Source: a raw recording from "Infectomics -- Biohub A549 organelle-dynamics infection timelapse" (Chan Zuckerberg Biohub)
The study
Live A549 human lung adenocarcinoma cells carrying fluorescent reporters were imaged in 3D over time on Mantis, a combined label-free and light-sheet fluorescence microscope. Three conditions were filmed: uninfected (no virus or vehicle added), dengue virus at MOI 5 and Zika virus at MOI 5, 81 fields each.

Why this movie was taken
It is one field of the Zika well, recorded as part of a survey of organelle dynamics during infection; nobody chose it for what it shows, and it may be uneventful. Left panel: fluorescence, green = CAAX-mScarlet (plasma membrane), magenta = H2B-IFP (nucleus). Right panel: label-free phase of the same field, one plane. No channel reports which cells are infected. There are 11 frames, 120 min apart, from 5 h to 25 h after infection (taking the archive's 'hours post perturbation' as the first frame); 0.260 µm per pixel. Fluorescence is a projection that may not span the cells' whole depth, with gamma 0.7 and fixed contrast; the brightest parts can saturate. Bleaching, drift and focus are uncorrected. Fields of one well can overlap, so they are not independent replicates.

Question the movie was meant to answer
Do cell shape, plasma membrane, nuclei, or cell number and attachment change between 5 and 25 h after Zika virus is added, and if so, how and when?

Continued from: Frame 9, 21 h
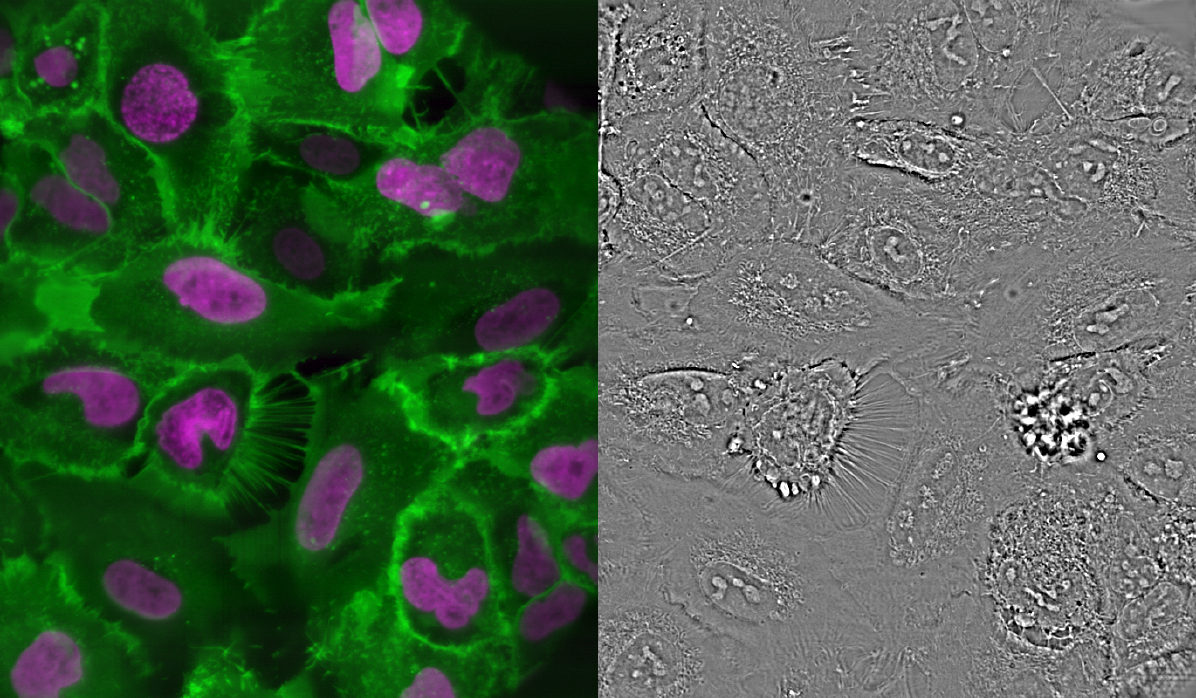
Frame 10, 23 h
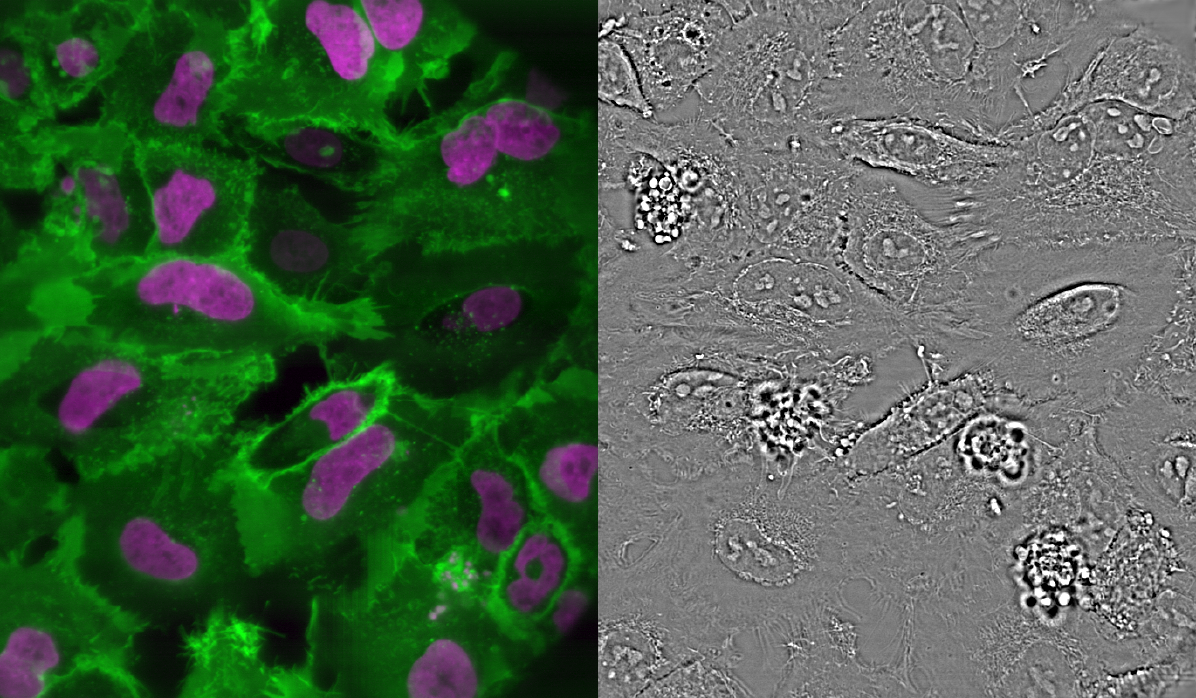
The cells with the most deformed nuclei are now dying. Where the horseshoe- and V-nucleus cells stood, refractile granular masses have replaced their bodies, over scattered specks of H2B, so chromatin has broken up within 2 h. This fits apoptosis and makes the earlier indentation, granularity and contraction look like a pre-death sequence. Zika is a plausible cause, but infection is unmarked. One weakly labelled daughter in the upper cluster has probably died too: a similar mass lies there, with one main dim nucleus left.

The irregular-nucleus cell has probably survived and migrated, elongating against a neighbour and trailing CAAX-rich threads; the earlier mass may have been carried along. A small granular cell near the lower margin now has a ring-shaped nucleus, perhaps another in decline.

Other cells continue normally. The prophase-like nucleus has given way to two similar nuclei, supporting division; the comma-shaped nucleus has rounded out. Most cells remain attached, with membrane covering the horseshoe cell's former site.

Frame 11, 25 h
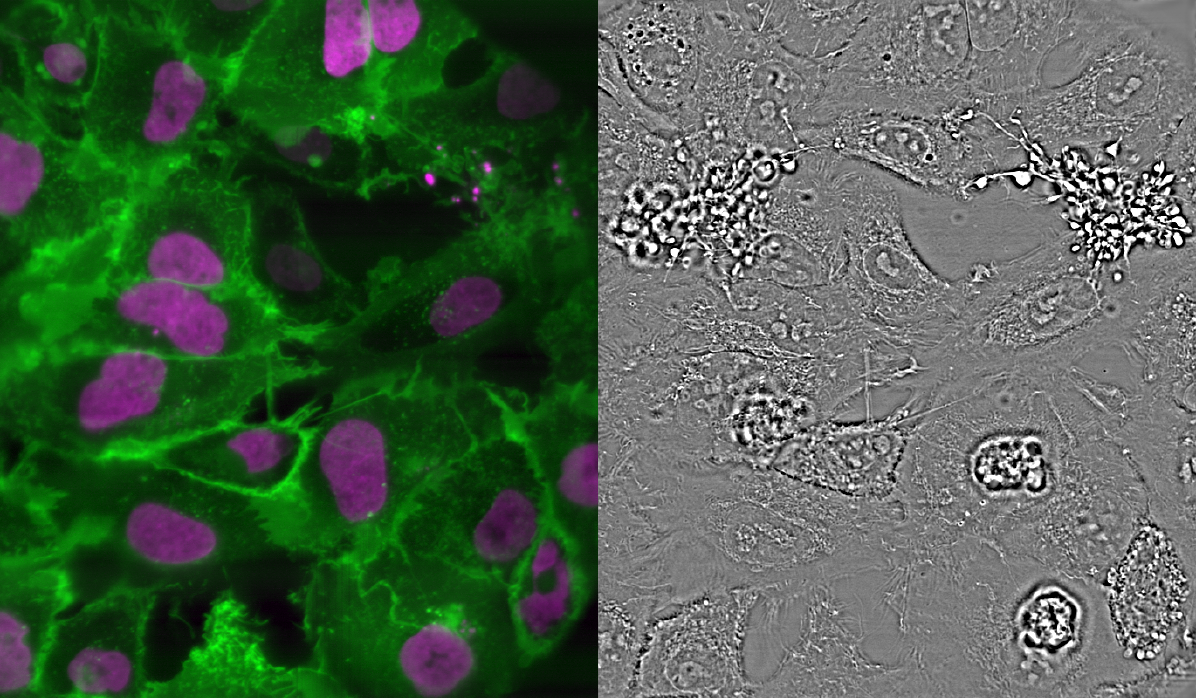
Cell death is spreading through the epithelium. The adjacent pair of H2B-bright nuclei in the upper sheet has been lost within 2 h, leaving condensed H2B specks in a granular mass with beaded, branching processes, as in apoptotic disassembly. These cells can be followed back to the probable sisters that appeared at 7 h joined by a chromatin bridge, so they stayed neighbours and died in the same interval. Both nuclei looked largely intact at 23 h, so a long visible decline is not required. A bare clearing has opened beside the mass, probably where the dying cells pulled away.

In the upper cluster the remaining dim daughter nucleus is gone and the mass there has enlarged, so both daughters have probably died. The ring-nucleus cell is still intact but narrower and coarsely granular, with patchy H2B. Two older dead bodies are now compact and sharply bounded, from shrinkage or perhaps engulfment by neighbours.

The irregular-nucleus cell survives, pulling away on CAAX-rich threads, and the micronucleus persists. Most other cells stay spread. Late, patchy loss fits Zika damage, and three uninfected fields of this experiment show no comparable break-up by 25 h. Without an infection marker, the cause remains unproven.

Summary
A549 cells hold a flat sheet through adhesion, and they close gaps by extending lamellae, migrating and dividing. From 5 to 17 h these processes dominated. Flanking cells narrowed the main gap by 11 h, left only a pocket at 15 h and filled it by 17 h. Replacement of single nuclei by pairs at 7, 9, 13, 17, 21 and 23 h suggests divisions. The best supported are the 7 h pair, joined by an H2B bridge until at least 15 h, the low-CAAX pair, and the mottled nuclei at 19 and 21 h that gave way to two. Several contracted cells and notched nuclei recovered, showing that these changes can be mechanical and reversible.

From 15 h, some nuclei became kidney-shaped beside dense granules, and by 19 h indentation affected several neighbours. At 21 h the horseshoe-nucleus cell contracted on retraction fibres and a granular mass appeared beside another. By 23 h the horseshoe- and V-nucleus cells had given way to masses with H2B specks. More cells broke up by 25 h, probably by apoptosis, while survivors stayed spread and respread.

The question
Partly answered. Early shape changes (5–13 h) were mostly migration, respreading and probable division. Persistent nuclear indentation with perinuclear granularity began around 15–17 h, local contraction followed at 19–21 h, and patchy death was clear at 23–25 h. Adhesion failed locally, not across the sheet. CAAX signal over cells fell by about 30% and H2B by nearly half, as in uninfected fields, so this dimming is probably bleaching. Division added cells while death removed them, but migration and drift prevent a reliable net count. The 15, 21 and 25 h frames show the sequence best. Two other Zika fields also gained granular masses from 19 h, while three uninfected fields showed no new ones by 25 h, which favours a link to infection. With one well each, possible overlap of fields and no infection marker, it is not proof. Death at 23–25 h is early for epidemic strains in A549 cells but within the range of a faster one (PMC6912272).

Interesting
1. Persistent, deepening nuclear indentation beside granules preceded death in two cells, whereas a comma-shaped nucleus recovered. One early notched nucleus also recovered, yet its cell died some 14 h later without renewed deep notching. Indented nuclei occur in uninfected fields too, so indentation alone does not mark infection or doom. Viral replication compartments may press on the nucleus, but so may contraction. Confidence is moderate for the sequence and low for the cause. An ER reporter with NS3 or dsRNA staining, plus blinded tracking in uninfected wells, would test this.

2. Two pairs of probable sisters died close together: the dim pair at 23–25 h, and the bridged pair within one interval, about 18 h after it appeared. Inherited infection or stress, local viral spread or bystander signalling could explain this, as could DNA damage from the bridge, since broken bridges can injure DNA (PMC10131833), or chance. Confidence is moderate for kinship and low for the cause. Lineage tracking from faster imaging, with an infection reporter and a caspase sensor, could separate these.

3. Two dead bodies became compact and sharply bounded within the spread sheet by 25 h. Neighbours may be engulfing them, but shrinkage or bodies lying on top would look similar. Confidence is low. Full-depth membrane imaging with a pH-sensitive corpse label would show internalisation.

